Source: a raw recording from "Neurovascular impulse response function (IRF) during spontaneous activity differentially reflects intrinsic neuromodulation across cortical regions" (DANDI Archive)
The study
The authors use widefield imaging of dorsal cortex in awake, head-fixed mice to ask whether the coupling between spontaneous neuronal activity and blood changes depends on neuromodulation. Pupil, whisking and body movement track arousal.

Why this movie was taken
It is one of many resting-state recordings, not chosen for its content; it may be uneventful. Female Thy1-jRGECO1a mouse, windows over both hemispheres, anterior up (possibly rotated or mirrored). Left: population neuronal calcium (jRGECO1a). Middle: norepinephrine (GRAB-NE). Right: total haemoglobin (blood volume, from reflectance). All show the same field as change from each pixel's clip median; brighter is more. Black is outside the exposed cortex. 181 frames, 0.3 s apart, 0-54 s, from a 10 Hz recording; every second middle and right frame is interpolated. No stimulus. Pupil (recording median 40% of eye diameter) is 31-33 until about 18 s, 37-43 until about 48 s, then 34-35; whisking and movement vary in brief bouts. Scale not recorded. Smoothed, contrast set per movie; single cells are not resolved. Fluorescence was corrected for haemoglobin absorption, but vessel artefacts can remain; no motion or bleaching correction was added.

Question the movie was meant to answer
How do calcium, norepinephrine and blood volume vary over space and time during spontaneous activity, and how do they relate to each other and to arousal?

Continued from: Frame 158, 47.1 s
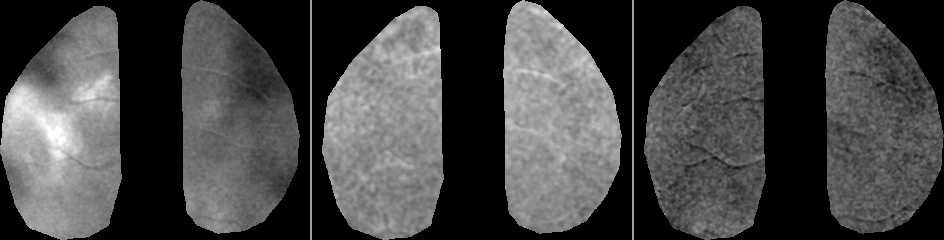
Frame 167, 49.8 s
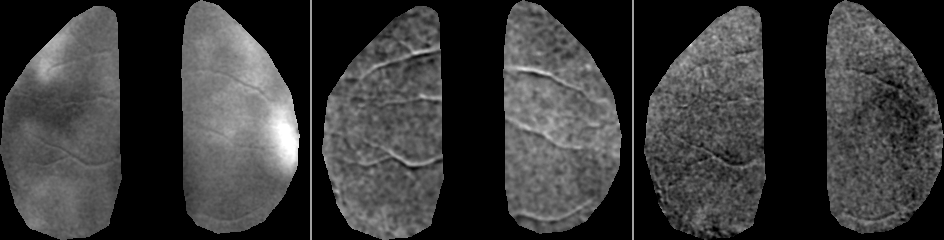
Norepinephrine probably falls as arousal subsides, and vessels begin to refill unevenly. GRAB-NE peaks around 47.4 s, weakens by 48.0 s, is near its median by 48.6 s and below it through 49.8 s, matching the smaller pupil after about 48 s. Most of the drop comes while haemoglobin is flat, and it persists whether vessel lines are dark or bright, so absorption or movement alone fits poorly.

Total haemoglobin is lowest at 48.0-48.6 s, recovers slightly by 49.2 s and sags again by 49.8 s. Only anterolateral cortex of the hemisphere that burst at 47.1 s keeps refilling, gaining nearly 1 µM; medial cortex and the opposite side stay drained. Delayed dilation or relief of noradrenergic constriction could act there, but so local a recovery shows that falling GRAB-NE does not release all vessels together.

The 47.1 s pyramidal burst collapses within 0.3 s. Small lateral foci appear on both sides at 48.0 s, the usually quieter medial patch is active at 48.3 s with lateral cortex suppressed, and scattered foci follow at 49.2 s. Mirrored anterolateral foci fire strongly at 49.5 s, and by 49.8 s the opposite lateral cortex fires beside the drained territory, too recently to judge its blood response.

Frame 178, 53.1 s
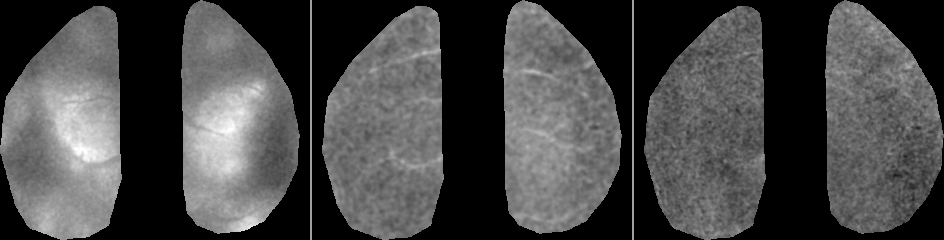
Blood returns to anterolateral cortex of both hemispheres after repeated pyramidal bursts there, another case of local coupling within a wider refilling. Mirrored anterolateral foci fire again at 50.7 s, following those at 49.5 s; haemoglobin there rises above its median by 50.4-51.0 s and peaks near 51.6 s, a plausible arteriolar lag. The drained lateral cortex, whose 49.8 s burst is gone by 50.4 s, refills only to about its median by 51.0 s. The field as a whole fills until 52.2 s, suggesting added vasomotion, then loses blood widely by 52.8 s.

GRAB-NE dips anteriorly at 51.0-51.6 s, where haemoglobin is highest, so absorption probably contributes. It then falls slightly as blood drains at 52.8 s, so its modest brightening by 53.1 s is not simply reduced absorption; body movement is more than twice its median at 52-54 s, and brief norepinephrine release is possible despite the small pupil.

Pyramidal activity moves into mirrored medial patches at 51.0 s and quiets by 51.6 s. At 52.5 s one hemisphere's lateral activity skirts its quieter medial patch; by 53.1 s that patch joins a large bilateral medial burst while lateral cortex is suppressed. The boundary thus separates populations that can be recruited differently, not a permanently silent area. The blood loss comes too early to be the burst's vascular response.

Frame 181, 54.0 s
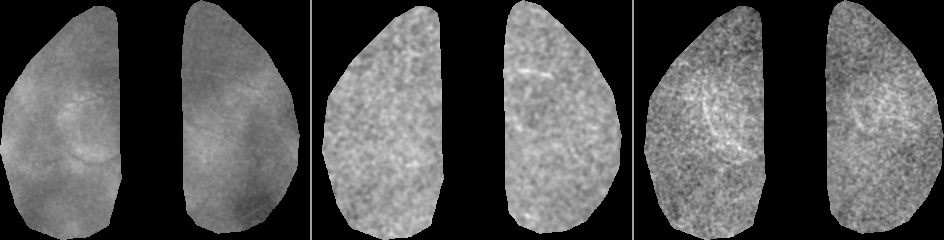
Blood volume follows the large medial pyramidal burst into probably sensorimotor cortex of both hemispheres, another clear case of local neurovascular coupling. Calcium peaks near 53.4 s, fades by 53.7 s and is nearly gone by 54.0 s, leaving a faint rim in one hemisphere and a posterolateral low in the other. Medial haemoglobin is still low at 53.4 s and clearly raised by 54.0 s, by about 1.4 µM in one hemisphere and 0.8 µM in the other, most along a curved branch beside the first hemisphere's medial patch. A lag of no more than about 0.6 s behind peak calcium fits early arteriole dilation. Vessel edges are marked at 53.4 s, but this branch brightens as the paired edges fade, so brain movement alone is unlikely.

GRAB-NE also brightens broadly by 54.0 s as haemoglobin rises, so reduced absorption cannot explain it, though imperfect correction might. Body movement and whisking are raised in these last seconds, so norepinephrine may be rising with a brief movement although the pupil is small; if so, any constriction has not prevented this local dilation. The recording ends before the response can be followed.

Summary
Pyramidal populations drive fast cortical activity. Active neurons and their neighbours can dilate arterioles, while norepinephrine is known to constrict them. Here calcium switched between lateral, anterolateral and medial territories within 0.3-0.9 s, often roughly mirrored across the midline through callosal links or shared thalamic drive, but sometimes one-sided (8.4, 15.0, 47.1 s). The largest bursts (18.9-20.4, 34.2, 53.4 s) were medial or nearly cortex-wide, at or near raised body movement. Blood volume changed more slowly. It rose with anterolateral activity (6.6-7.2, 27.0-27.6, 51.0-51.6 s) and after most strong medial bursts (19.8-21.0, 34.8, 40.8, 54.0 s). GRAB-NE averaged about 0.4% below its median until 18 s, 0.3% above it with the pupil larger, and below it again after 48 s, before brightening at the end. Its clearest peaks were at 19.8, 24.0-25.8, 33.6-34.2, 42.0-43.2 and 47.4 s, separated by fast dips.

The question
The movie answers it partly. Calcium is regional and fast; haemoglobin is slower, mixing local responses with field-wide swings; GRAB-NE is the most even. In medial cortex, blood volume follows calcium best at about 0.6 s (correlation 0.5-0.7); coupling is weaker laterally, and the 45.3 and 47.1 s bursts bring no medial rise. GRAB-NE follows the pupil over 2 s averages (correlation 0.8). It shows almost no overall relation to blood volume: they oppose each other at 42.0 and 47.4 s, but both rise at 18.6-19.8 and 54.0 s. Even the pupil link is not proof of norepinephrine: a mutant, norepinephrine-insensitive sensor in another mouse fluctuates as much and follows its pupil as closely, and other work finds GRAB-NE and inert GFP alike at locomotion onset (PMC12119086). One short clip cannot show that norepinephrine changes the coupling.

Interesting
First, a quieter medial patch is repeatedly ringed by active cortex in one hemisphere (11.7, 34.2, 40.2 s; faintly at 43.5 and 54.0 s), with a similar ring in both hemispheres at 45.3 s, yet it joins the largest bursts (18.9, 53.4 s). It could be a separately recruited body-map area. I am fairly sure of the boundary, less of its identity; sensory mapping and local silencing would test it.

Second, lateral and anteromedial sites fire together in one hemisphere at 15.0 and 47.1 s. Linked whisker sensory and motor areas are plausible, but whisking is no higher than its median around both, so confidence is low. Aligning each whisker's movement with calcium, then silencing one site, would test this.

Third, branches in one hemisphere's anterolateral cortex darken repeatedly (12.9, 35.4, 41.4, 44.4 s), with GRAB-NE low, middling or high. Local vasomotion could set whether bursts recruit blood. Confidence is moderate for narrowing, low for cause; two-photon measurement of arteriole diameter with adrenergic block or locus coeruleus silencing would separate intrinsic rhythm from norepinephrine.

